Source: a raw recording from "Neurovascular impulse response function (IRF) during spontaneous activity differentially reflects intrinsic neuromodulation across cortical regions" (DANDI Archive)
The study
The authors image the dorsal cortex of awake, head-fixed mice through a wide-field microscope during spontaneous activity, and ask whether the coupling between neuronal activity and blood vessels depends on neuromodulation and arousal, and whether it differs across cortical regions.

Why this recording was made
It is one of many resting runs, not chosen for what it shows, so it may be uneventful. Female Thy1-jRGECO1a mouse Thy1_302, no stimulus. Four simultaneous panels show one hemisphere (front up, midline left; possibly rotated or mirrored), brighter meaning more. Left to right: neuronal calcium (jRGECO1a); norepinephrine (GRAB-NE sensor); change in total hemoglobin (blood volume); change in deoxyhemoglobin. All are changes from baseline, smoothed, with fixed grey scales; black is outside the brain mask. Single cells are not resolved. Vessel outlines or dimming as vessels dilate in panels 1-2 can be artefacts. Excerpt of 56.1 s, 188 frames, about 0.3 s apart, each averaging three originals; no motion or bleaching correction was added for this clip. Scale not recorded. Separately recorded pupil diameter (run median 0.23) is 0.28-0.31 at about 27-36 s and peaks at 0.42 at about 47-49 s; whisking is highest at about 43-49 s.

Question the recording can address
How do calcium, norepinephrine and the hemoglobin signals vary over time and across the cortex, and how do they relate to each other and to pupil size and whisking?

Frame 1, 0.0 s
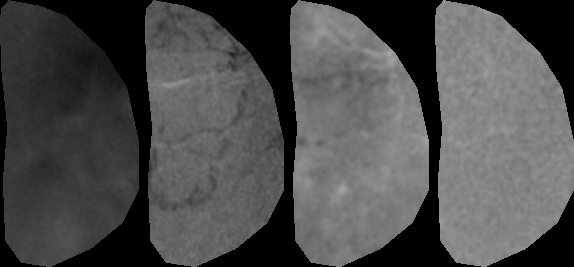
The dorsal cortex couples neurons to their blood supply. Thy1-driven jRGECO1a reports calcium, and so pooled spiking and synaptic drive, in excitatory, mainly pyramidal neurons. Axons from the locus coeruleus release norepinephrine across the sheet, and GRAB-NE reports it outside cells. In other work, active neurons and astrocytes relax arteriolar smooth muscle within about a second or two, so blood volume rises and fresh inflow washes out deoxyhemoglobin; norepinephrine raises arousal but can also constrict arterioles through adrenergic receptors. With no stimulus, this run tests how these influences combine as the mouse's arousal drifts, and whether regions differ.

At the start, cortical neurons appear to be in a low-activity state: calcium is dim nearly everywhere, lowest in an anterolateral patch and only slightly higher posteriorly. Norepinephrine is fairly even across the tissue; its dark branching lines, and the pale streak that matches a dark line in total hemoglobin, are probably blood absorption rather than local release. Blood volume is less uniform, raised along anterior surface vessels and in small posterior spots, so some vessels may still carry the outcome of earlier activity. Deoxyhemoglobin is nearly flat, showing no regional oxygenation change. One frame cannot show whether any signal is rising or falling.

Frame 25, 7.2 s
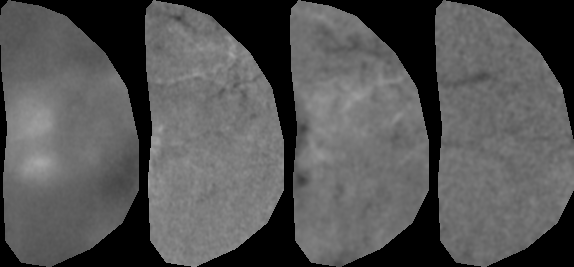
Excitatory neurons leave the quiet state in brief, separate population bursts rather than one sustained activation. Before 3.3 s they fire only in faint, short-lived patches. A cortex-wide burst with lateral patches peaks at 3.6 s, a small posterolateral focus fires at 4.8 s, a weaker broad pulse peaks at 5.4 s, and two medial patches peak at 6.6 s and are already fading at 7.2 s. Recurrent and long-range connections probably recruit these assemblies together, but the frames cannot show whether activity spread between them.

Blood volume dips across the cortex at 2.1 and 5.4 s and refills after each, a rapid swing that begins before the first burst. On top of it, a branch running from lateral cortex toward the anterior-central assembly fills at 4.2-4.8 s, about 1 s after that assembly's peak, which fits local arterial dilation. Deoxyhemoglobin falls across the cortex while the first burst is still rising, too early to be washout by its own hyperemia; it falls most in surface vessels draining toward the midline, probably veins, and rebounds at 5.7 s after the second dip. GRAB-NE mirrors both dips, so changing blood absorption may explain it.

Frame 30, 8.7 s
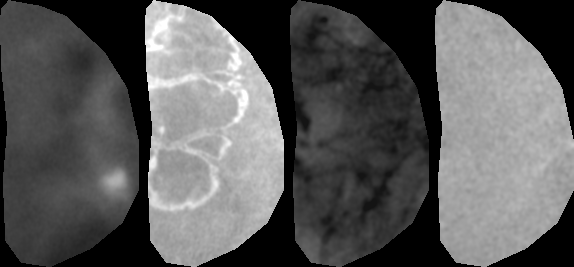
Cortical vessels lose blood nearly everywhere in a third dip, about 3.3 s after the last, so a recurring drive shared across the cortex fits better than one pulse of noradrenergic constriction. Total hemoglobin falls from about 7.8 s, first anteriorly and posteriorly, then throughout, while GRAB-NE rises in the tissue between vessels as well as along them. The bright branching outlines probably mark narrowing or emptying surface vessels that absorb less light. The two signals change together and less absorption can itself raise GRAB-NE, so any release is unproven.

Deoxyhemoglobin first drops along two vessels running to the midline (7.5-8.1 s), then rises diffusely by 8.7 s. That sequence suggests outflow was briefly better oxygenated before perfusion fell behind oxygen use.

Central and medial tissue shows a local response within the dip: at 7.5-7.8 s it holds about 1 uM more blood than posterolateral cortex, roughly 1 s after its assemblies peaked at 6.6 s, and the excess is gone by 8.7 s. Excitatory neurons meanwhile switch assemblies: medial calcium fades by about 8.1 s and a posterolateral focus fires at 8.4-8.7 s.

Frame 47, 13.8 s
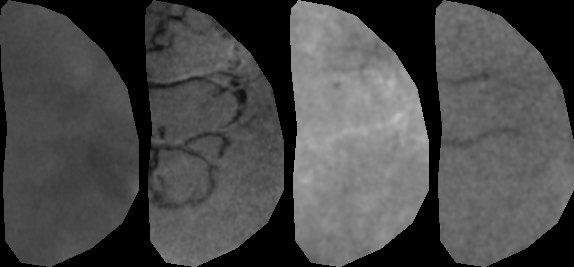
Cortical vessels refill, empty again and refill, so the loss at 8.7 s was one phase of a rapid blood-volume swing, not a lasting state. Total hemoglobin recovers by 10.2 s, falls broadly at 11.4 s, 2.7 s after the last trough, and is high again at 13.8 s. GRAB-NE mirrors each swing, most sharply along vessels; changing blood absorption may produce much of that signal, although smaller real release remains possible.

Draining vessels, probably veins, carry more deoxyhemoglobin at 9.6 s, about a second after the blood-volume trough, as expected when poorly supplied tissue extracts more oxygen. They carry less at 13.8 s, when fresh inflow probably washes it out. Paired light and dark vessel edges at 12.9 s suggest slight brain movement.

Excitatory activity moves from the spent posterolateral focus to anterior patches (9.6-10.5 s), returns posterolaterally at 10.8 s, spreads over central and lateral cortex at 11.1 s and is over by 11.4 s. A separate lateral patch fires at 12.6 s before calcium becomes nearly uniform and low. The last refill could include a delayed response to that patch, but its cortex-wide extent suggests a shared vascular or systemic drive.

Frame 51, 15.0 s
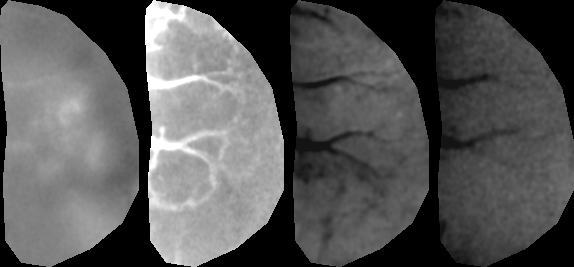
Surface veins abruptly lose blood where they approach the midline, while excitatory neurons enter a new burst as whisking rises above its usual level. Total hemoglobin falls gradually from 14.1 s, then drops sharply between 14.7 and 15.0 s, most in the midline trunks and their branches. Deoxyhemoglobin has been falling across the tissue since about 13.2 s, before the burst, and drops further in the trunks at 15.0 s. In contrast to the diffuse deoxyhemoglobin rise at 8.7 s, this suggests that venous blood itself is leaving. A 0.3 s collapse is probably too fast for arteriolar muscle alone. A pressure change that squeezes or drains veins toward the midline sinus, perhaps during a body movement, fits better, although brain displacement could contribute.

Calcium rises from 14.1 s and forms lateral and central patches by 14.4 s, before the sharp drop. Their shapes do not follow vessels, so they probably reflect real assemblies, though reduced absorption may lift the later diffuse signal. GRAB-NE also brightens between vessels, so arousal-linked release is possible, but its saturated venous outlines are probably absorption artefact.

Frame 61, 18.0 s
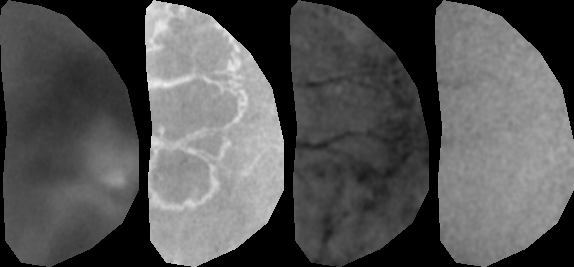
A local neurovascular response rides on the faster blood-volume swings. Excitatory neurons keep an anterior-central patch active through 15.9 s, and broader firing resumes at 16.2-16.8 s. Blood volume rises over the anterior-central tissue from 15.6 s and is clearest at 17.1-17.4 s, about 1-3 s after that burst began, while small vessels there darken in GRAB-NE, as dilating, absorbing vessels would.

The posterior midline vein partly refills by 15.9 s, empties again with low deoxyhemoglobin at 16.2-16.5 s, and only partly recovers by 17.1 s, which favors repeated pressure changes or movement over arteriolar muscle. GRAB-NE rises and falls with it, probably too fast for norepinephrine clearance.

The 18.0 s loss differs: lateral and posterior vessels empty while deoxyhemoglobin rises throughout, resembling 8.7 s. Arterial inflow is probably falling behind oxygen use. Meanwhile, a lateral assembly emerging at 17.4 s becomes a strong posterolateral focus as other neurons quiet. Reduced absorption would brighten calcium, so that quieting is probably real.

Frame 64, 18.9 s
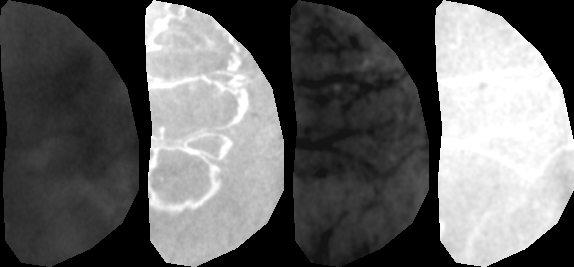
Cortical blood supply now appears to fall well behind oxygen use, extending the 18.0 s loss. Total hemoglobin drops to its lowest by about 18.6 s, and the midline trunks are still empty at 18.9 s. Deoxyhemoglobin climbs over the same interval and keeps rising after the steep volume loss slows, averaging about 4 uM above baseline at 18.9 s. It stands out first along a posterolateral vessel at 18.3 s, then along the midline trunks at 18.6 s. At 15.0 s the veins lost both signals; here they hold less but more deoxygenated blood, fitting reduced arterial inflow. The rise is very fast, so movement or optical crosstalk may exaggerate it.

A posterolateral patch beside the recent neuronal focus gains less deoxyhemoglobin, but it also lost less during the earlier falls, so this is probably a lasting regional property or an optical one rather than tissue spared by local dilation. Excitatory activity shifts to the lateral edge (18.3-18.6 s), then subsides, although deoxyhemoglobin absorption may deepen that dimming. GRAB-NE brightens mainly along emptying vessels, leaving noradrenergic constriction unproven.

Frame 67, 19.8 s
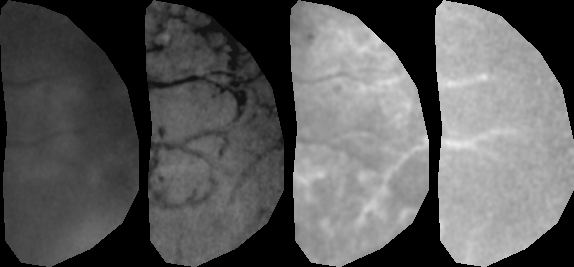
Arterial inflow appears to return and begins flushing deoxygenated blood out through the veins. Total hemoglobin recovers from 19.2 s, first along lateral cortex, then in posterior spots and along a posterolateral vessel. Tissue deoxyhemoglobin falls from about 4 uM above baseline at 19.2 s to 3 at 19.5 s and 1.6 at 19.8 s, still raised, while the midline trunks keep about 1 uM more than their surroundings. This tissue-before-vein order fits renewed perfusion and supports the reduced-inflow reading at 18.9 s. The posterolateral vessel now gains blood without standing out in deoxyhemoglobin, so it is probably arterial or carrying well-oxygenated blood.

The refill there follows the 17.4-18.3 s posterolateral neuronal activity by about 1-2 s, so local dilation may contribute, but the cortex-wide recovery suggests a shared drive.

Excitatory neurons fire briefly in an anterolateral patch at 19.2 s, then at the posterior edge by 19.8 s, with a weak broader rise. Added blood would dim calcium, so these are probably real. GRAB-NE vessels flip from bright to dark within 0.6 s, mainly tracking absorption; any fall in norepinephrine is unproven.

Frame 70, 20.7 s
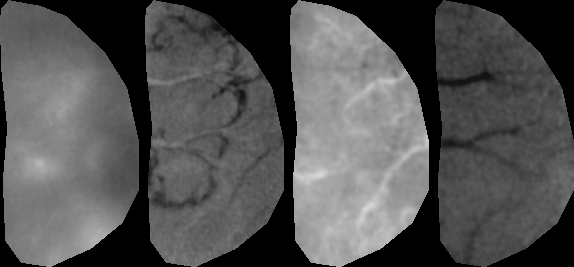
Arterial inflow now overshoots, and well-oxygenated blood reaches the veins. Total hemoglobin peaks around 20.1-20.4 s, mostly along posterolateral, anterolateral and short medial vessels that do not stand out as deoxygenated, strengthening the case that they are arteries. Tissue deoxyhemoglobin falls steadily. The midline trunks lose their excess by 20.1 s, then drop well below the surrounding tissue by 20.7 s. They show no comparable loss of total hemoglobin, so unlike at 15.0 s their blood is probably becoming oxygenated rather than leaving.

Excitatory neurons pass from small lateral patches (20.1 s) to an anterolateral focus (20.4 s), then join a broad burst at 20.7 s, strongest in a posteromedial focus, an anterior-central zone and the posterior edge. This burst follows the blood-volume peak, so it cannot have caused it; earlier activity or a shared arousal or systemic drive could have. Falling absorption may lift the diffuse calcium, but not readily the compact focus.

GRAB-NE dips, then recovers as blood volume eases; release with the burst is possible but unproven.

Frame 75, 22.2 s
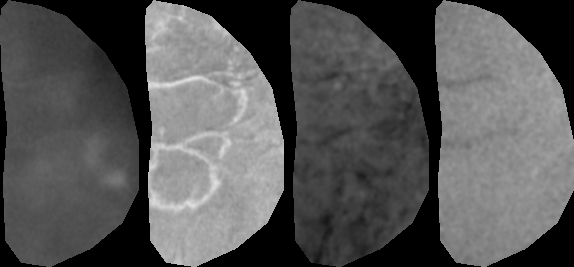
Arterial supply turns down again, and this time the order is clear: blood volume falls first, then tissue oxygenation. Total hemoglobin declines steadily from 21.0 s, with the probable posterolateral artery fading by 21.9 s. Deoxyhemoglobin stays low until about 21.6 s, then rises diffusely and most steeply by 22.2 s. The midline veins remain less deoxygenated than surrounding tissue, as expected if they still carry blood from the earlier overshoot.

The broad burst is already fading by 21.3 s, yet blood volume falls over the next second instead of rising. Local dilation may be present but outweighed by a shared drive. This trough comes 3-4 s after the last, faster than typical 0.1 Hz vasomotion, so its source remains unclear.

Activity moves to an anterolateral focus (21.6 s), then a strong posterolateral one (21.9 s), now weakening. Falling absorption should brighten calcium, so the wider quieting is probably real. GRAB-NE rises in tissue while its vessel loops flip from dark to bright; absorption explains much of this, and release remains possible.

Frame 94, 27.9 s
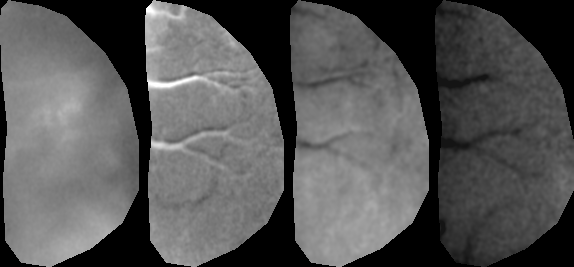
Excitatory neurons enter a cortex-wide burst, about as broad as that at 15.0 s, as the midline veins again lose both total and deoxygenated hemoglobin at 27.9 s, repeating the 15.0 s pairing. Calcium forms compact central patches and a posterior zone that do not follow vessels, so real assemblies are probably active. Deoxyhemoglobin also plunges throughout, from 27.3 s, so reduced absorption may inflate the diffuse calcium rise.

Earlier bursts were regional: an anterolateral focus with a posterolateral band at 23.1 s, then a wide lateral-posterior zone at 25.2 s. Blood volume refills by 23.1 s and empties again, anterior tissue first, to a trough at 25.5-25.8 s. Each trough is followed within about half a second by a deoxyhemoglobin surge: a rise of about 4 uM to a modest peak at 22.5 s, then a larger peak at 26.1 s that normalizes by 27.0 s as anterior vessels refill. This repeated order supports lagging inflow after each loss, although movement or optical crosstalk may contribute.

The burst falls near the onset of modest pupil dilation, suggesting rising arousal, but tissue GRAB-NE shows no clear matching increase; its bright veins mirror blood loss.

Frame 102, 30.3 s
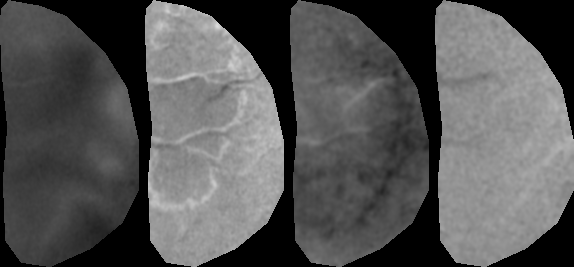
A sustained neuronal burst now appears to recruit its own feeding vessel, the clearest neurovascular response so far. Excitatory neurons keep an anterior-central focus active from 27.6 s; it peaks at 28.8 s and is gone by 29.4 s. Blood volume rises around it from 29.1 s, and a branch running from the lateral cortex to the focus, the one that filled at 4.5 s, stands out at 29.4-29.7 s, about 0.6-0.9 s after the calcium peak but nearly 2 s after firing began. It shows no excess deoxyhemoglobin, so it is probably an arterial branch dilating, perhaps through signals conducted upstream from the active tissue.

That branch still holds extra blood at 30.0-30.3 s and stays dark in GRAB-NE while lateral and posterior cortex loses blood and other vessel loops turn bright. Local dilation thus partly resists the shared downswing. Deoxyhemoglobin rises everywhere, including around the focus, suggesting inflow is again lagging oxygen use. Tissue GRAB-NE rises during the modest pupil dilation, so release is possible, but blood loss could produce it too. Weak lateral calcium patches emerge as the remaining cortex quiets.

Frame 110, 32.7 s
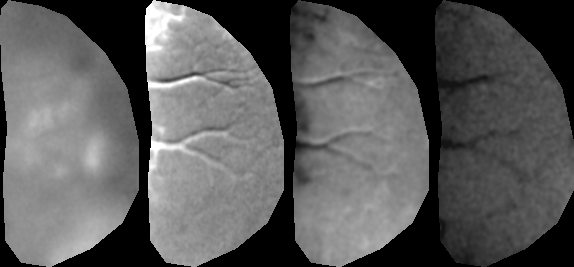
Cortical blood supply completes another trough and refill, and excitatory neurons then enter a new broad burst as whisking rises again. Total hemoglobin bottoms near 30.6-30.9 s. Deoxyhemoglobin rises through tissue and stands out in the midline veins by 30.9 s; tissue starts to clear at 31.8 s, when the veins stand out most, and both approach baseline by 32.1 s. This repeats the reduced-inflow sequence of 18.9-19.8 s. However, the probable posterolateral artery also gains deoxyhemoglobin while losing total hemoglobin at 30.6 s. Arterial blood should change little, so crosstalk probably exaggerates the surge, or my arterial identification is wrong.

Lateral and posterior cortex refills before the burst at 32.4 s, so that burst cannot have caused it. Calcium forms a strong posterolateral focus, then central patches by 32.7 s. Their shapes suggest real assemblies, though falling deoxyhemoglobin may lift the diffuse signal.

Tissue along the midline loses both hemoglobin signals, as at 27.9 s, and paired light-dark vein edges now favor brain movement. GRAB-NE saturates anteromedially where blood is lowest, so noradrenergic release remains unproven despite modest pupil dilation.

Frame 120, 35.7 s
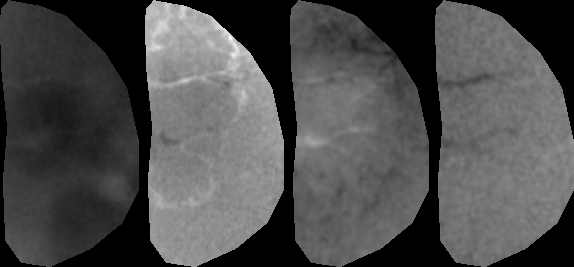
A sustained neuronal burst is followed by local hyperemia over much the same tissue, strengthening the 30.3 s account. Excitatory neurons shift from the posterolateral focus to an anterior-central one at 33.3 s, then a medial one at 33.6 s, and stay broadly active through 34.5 s. By 34.2 s the lateral feeding branch seen at 29.4 s fills again while lateral and posterior cortex loses blood. By 34.8-35.1 s central and medial tissue is engorged, about 1-2 s after the foci. The branch and neighboring loops darken in GRAB-NE, as dilating vessels would.

Deoxyhemoglobin climbs from its low but stays about 1-1.5 uM below baseline, without a clear local washout. The anterior midline vein is again relatively low at 35.1-35.7 s, possibly carrying oxygenated outflow.

Neurons fall nearly silent by 35.1 s. Calcium remains lowest centrally at 35.7 s, after blood volume drops, so absorption alone cannot explain it; this is probably a cortical down state, with one weak posterolateral patch. At 34.2-34.5 s GRAB-NE is about 1% higher than at earlier moments with similar hemoglobin, as the pupil reaches the top of its modest dilation, so some norepinephrine release is plausible.

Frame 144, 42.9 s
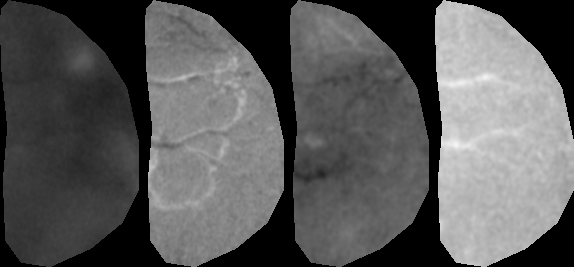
Cortical oxygenation keeps swinging as a whole, while excitatory neurons switch between regional bursts and quiet in a still mouse: whisking falls to its lowest of the clip. Deoxyhemoglobin peaks at 36.3, 39.3 and 42.6-42.9 s, each to about 2 uM above baseline, with recoveries between. At the last two peaks the anterior midline vein holds less blood, but more deoxygenated, which again fits reduced inflow. The peaks spread across the cortex rather than following active assemblies, so a shared vascular, respiratory or movement-related drive is more likely than local oxygen use.

Neurons give one brief, broad pulse at 36.0 s, fire laterally and posteriorly at 38.1 s, in an anterolateral patch at 39.9 s and weakly across the cortex at 40.2-40.5 s. A strong posterolateral focus at 41.4 s fades by 42.0 s; an anterolateral one persists to 42.9 s. Calcium dims at each deoxyhemoglobin peak, so absorption may deepen these quiet phases, though it cannot create that focus.

Tissue GRAB-NE at 42.9 s is lower than at 35.7 s despite less blood, and lower than at earlier moments with similar hemoglobin, so norepinephrine probably fell after the modest pupil dilation. No clear norepinephrine rise yet precedes the strong whisking.

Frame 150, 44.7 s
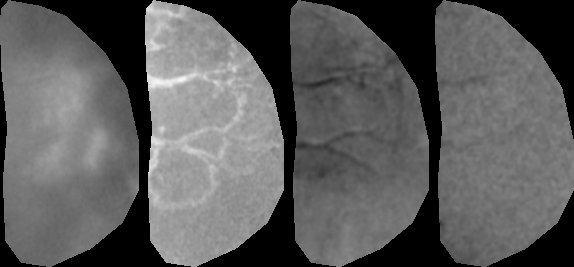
Excitatory neurons shift from isolated local firing to a broad cortical burst as strong whisking begins, consistent with rising arousal. The anterolateral assembly switches off at 43.2 s, fires again at 43.5 s and strengthens through 44.1 s. Wider activity joins at 44.4 s, and by 44.7 s compact central and lateral patches stand out that do not follow vessels.

Before this burst, blood volume refills, peaking near 43.8 s. Deoxyhemoglobin clears from tissue slightly before the midline veins, again suggesting renewed inflow; the anterior vein falls below surrounding tissue by 44.1 s. Total hemoglobin then drops abruptly in both midline trunks at 44.7 s, with only slight deoxyhemoglobin loss. Venous emptying or brain movement during whisking could explain this.

GRAB-NE follows the refill downward, then rises from 44.4 s. At 44.7 s posterior tissue has more GRAB-NE signal than at 42.9 s despite slightly more blood, so norepinephrine release is now more plausible, although lower deoxyhemoglobin absorption could contribute.

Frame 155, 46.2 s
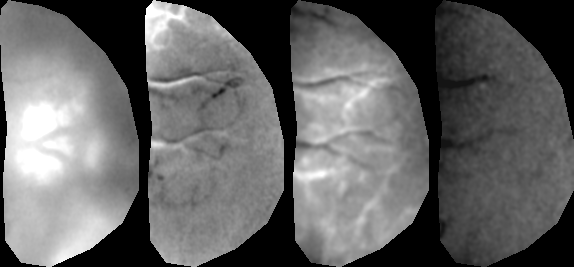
Excitatory neurons fire the strongest burst of the recording as whisking stays high, and feeding vessels dilate soon after. At 45.3 s two medial patches, with a posterior edge zone, take over from the weakening central and lateral activity; they saturate by 45.9 s and the lateral patch rejoins. The forked gap between the medial patches follows a vein, so it is probably absorption rather than silent neurons.

Total hemoglobin rises slightly by 45.9 s and steeply at 46.2 s, along medial, lateral and posterolateral branches, some of which darken in GRAB-NE. The steep rise comes within 0.3 s of the calcium peak but nearly 2 s after the burst began at 44.4 s, a delay that fits arterial dilation, perhaps boosted by arousal. Deoxyhemoglobin falls across the cortex from 45.6 s, before volume clearly peaks, and most in the anterior midline vein. Venous emptying and movement may contribute, since veins lose total hemoglobin and show paired edges.

The 44.7 s venous loss mostly reverses within 0.3 s, and GRAB-NE falls back with it. By 45.6-45.9 s, however, GRAB-NE is about 1% higher than at earlier moments with similar hemoglobin, in posterior and lateral tissue as well, so arousal-linked release is probable. Its anteromedial saturation, where deoxyhemoglobin is lowest, is less trustworthy.

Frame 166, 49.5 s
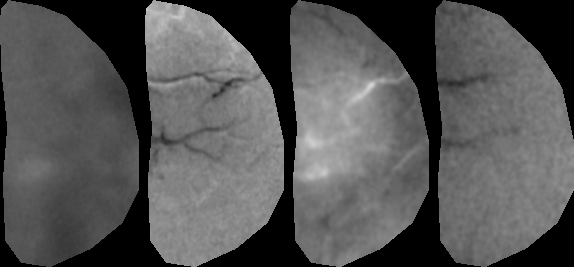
Strong, sustained excitatory firing now gives way to quiet, leaving behind the fullest functional hyperemia of the recording. The same medial and lateral assemblies weaken at 46.8 s, fire strongly again at 47.4 s, then fade to near silence by 48.9 s, apart from a weak posteromedial patch. Blood volume saturates medially at 46.8-47.4 s and remains raised through 49.2 s, outlasting firing. The lateral feeding and posterolateral vessels fill without excess deoxyhemoglobin, supporting arterial dilation.

Deoxyhemoglobin falls most in medial tissue and its veins, by about 4.7 uM against 2.8 laterally, giving the clearest local washout yet: supply probably exceeds neuronal oxygen use. Tissue rebounds by 48.3 s but stays 1-2 uM below baseline through 49.5 s, and the midline veins carry less still. By 49.5 s, extra blood persists mainly around the medial assemblies and the lateral branch.

This response accompanies strong whisking and peak pupil size, so arousal probably contributes, yet neurons quiet before the pupil peak ends. GRAB-NE still dips as blood volume peaks, but less than the absorption should make it: at 47.7-48.0 s it is slightly above baseline, whereas with similar hemoglobin at 20.7 s it was about 1% below. That fits raised norepinephrine, although movement during whisking adds uncertainty.

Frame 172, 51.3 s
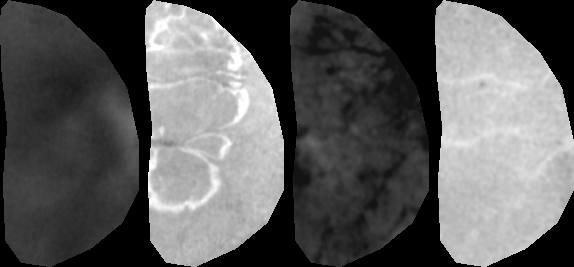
The functional hyperemia drains away, and the vessels then swing into one of their deepest troughs. The lateral feeding branch loses blood from 49.8 s while the posterior midline vein fills through 50.1 s, which fits blood passing from arteries to veins. Medial tissue keeps extra blood longest, to about 50.4 s. Anterior vessels empty from 50.4 s, and the whole cortex drops steeply by 51.3 s. Deoxyhemoglobin, flat until about 50.7 s, then surges in tissue and midline veins, suggesting inflow falls behind oxygen use. The posterolateral vessel again gains deoxyhemoglobin as it empties, so crosstalk contributes or it is not arterial.

Most excitatory neurons stay quiet. A lateral patch fires at 50.7 s, then a compact posterolateral focus at 51.0 s, too local to explain the trough.

At 49.8-50.1 s both hemoglobin signals are near baseline, yet GRAB-NE is about 1% above its level at earlier moments with the same hemoglobin, while the pupil is still wide and neurons are quiet. Norepinephrine is therefore probably still raised, and delayed noradrenergic constriction could contribute to the trough. The larger GRAB-NE rise at 51.3 s follows blood loss, and its posteromedial ring, bright at each earlier trough, is probably a vessel that total hemoglobin hardly resolves.

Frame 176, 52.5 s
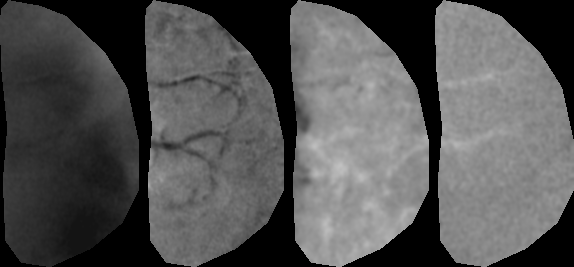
Arterial inflow now appears to return, ending the trough as in the earlier cycles. Deoxyhemoglobin keeps climbing through 51.6 s and fills the midline veins and a posterior tributary by 51.9 s. Blood volume is already recovering by then, posterior tissue ahead of anterior. Tissue deoxyhemoglobin falls by nearly half between 51.9 and 52.2 s, leaving the veins standing out most, and both are close to baseline by 52.5 s, as expected when fresh blood reaches tissue before veins. That tissue drop is quick for capillary washout, so crosstalk or movement may exaggerate it.

Most excitatory neurons remain quiet. The lateral patch gives way to a compact posterolateral focus at 51.6-51.9 s, silent by 52.2 s. Refill is strongest posteromedially, away from that focus, so a shared drive fits better than local dilation.

GRAB-NE collapses between 51.9 and 52.2 s as blood returns, probably too fast for norepinephrine clearance, so absorption dominates this swing even if a smaller noradrenergic excess persists under it. The posteromedial ring turns dark by 52.5 s, as at earlier refills, supporting its vascular origin.

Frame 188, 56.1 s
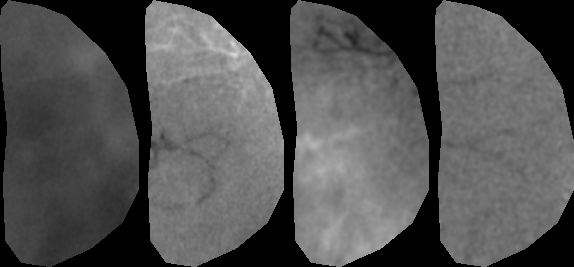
Anterior and posterior cortex part ways again, as at 31.8-33.6 and 46-48 s: posterior vessels fill while anterior vessels empty, so the shared drive does not act equally everywhere. Another cycle comes first. Total hemoglobin falls broadly to a trough at 53.7-54.0 s as deoxyhemoglobin rises in tissue, then in the posterior midline vein at 54.3 s, again fitting lagging inflow.

Excitatory neurons leave quiet through a posterolateral focus at 53.7-54.0 s and a posterior zone from 54.3 s, which peaks at 54.6 s at the posterior edge; weaker, broad activity follows to 55.8 s and dims at 56.1 s. Posterior blood volume climbs from 54.6 s and is highest at 55.5 s, about 1 s after that posterior burst, so local dilation probably contributes. Deoxyhemoglobin falls across the whole cortex, however, so a shared rise in inflow is also likely.

Anterior surface vessels empty from about 55.2 s and more deeply by 56.1 s, without local deoxyhemoglobin gain, unlike the reduced-inflow troughs. GRAB-NE brightens there, but mostly along those vessels; regional noradrenergic constriction is possible yet unproven. The posteromedial ring darkens as blood fills that region, supporting its vascular origin.

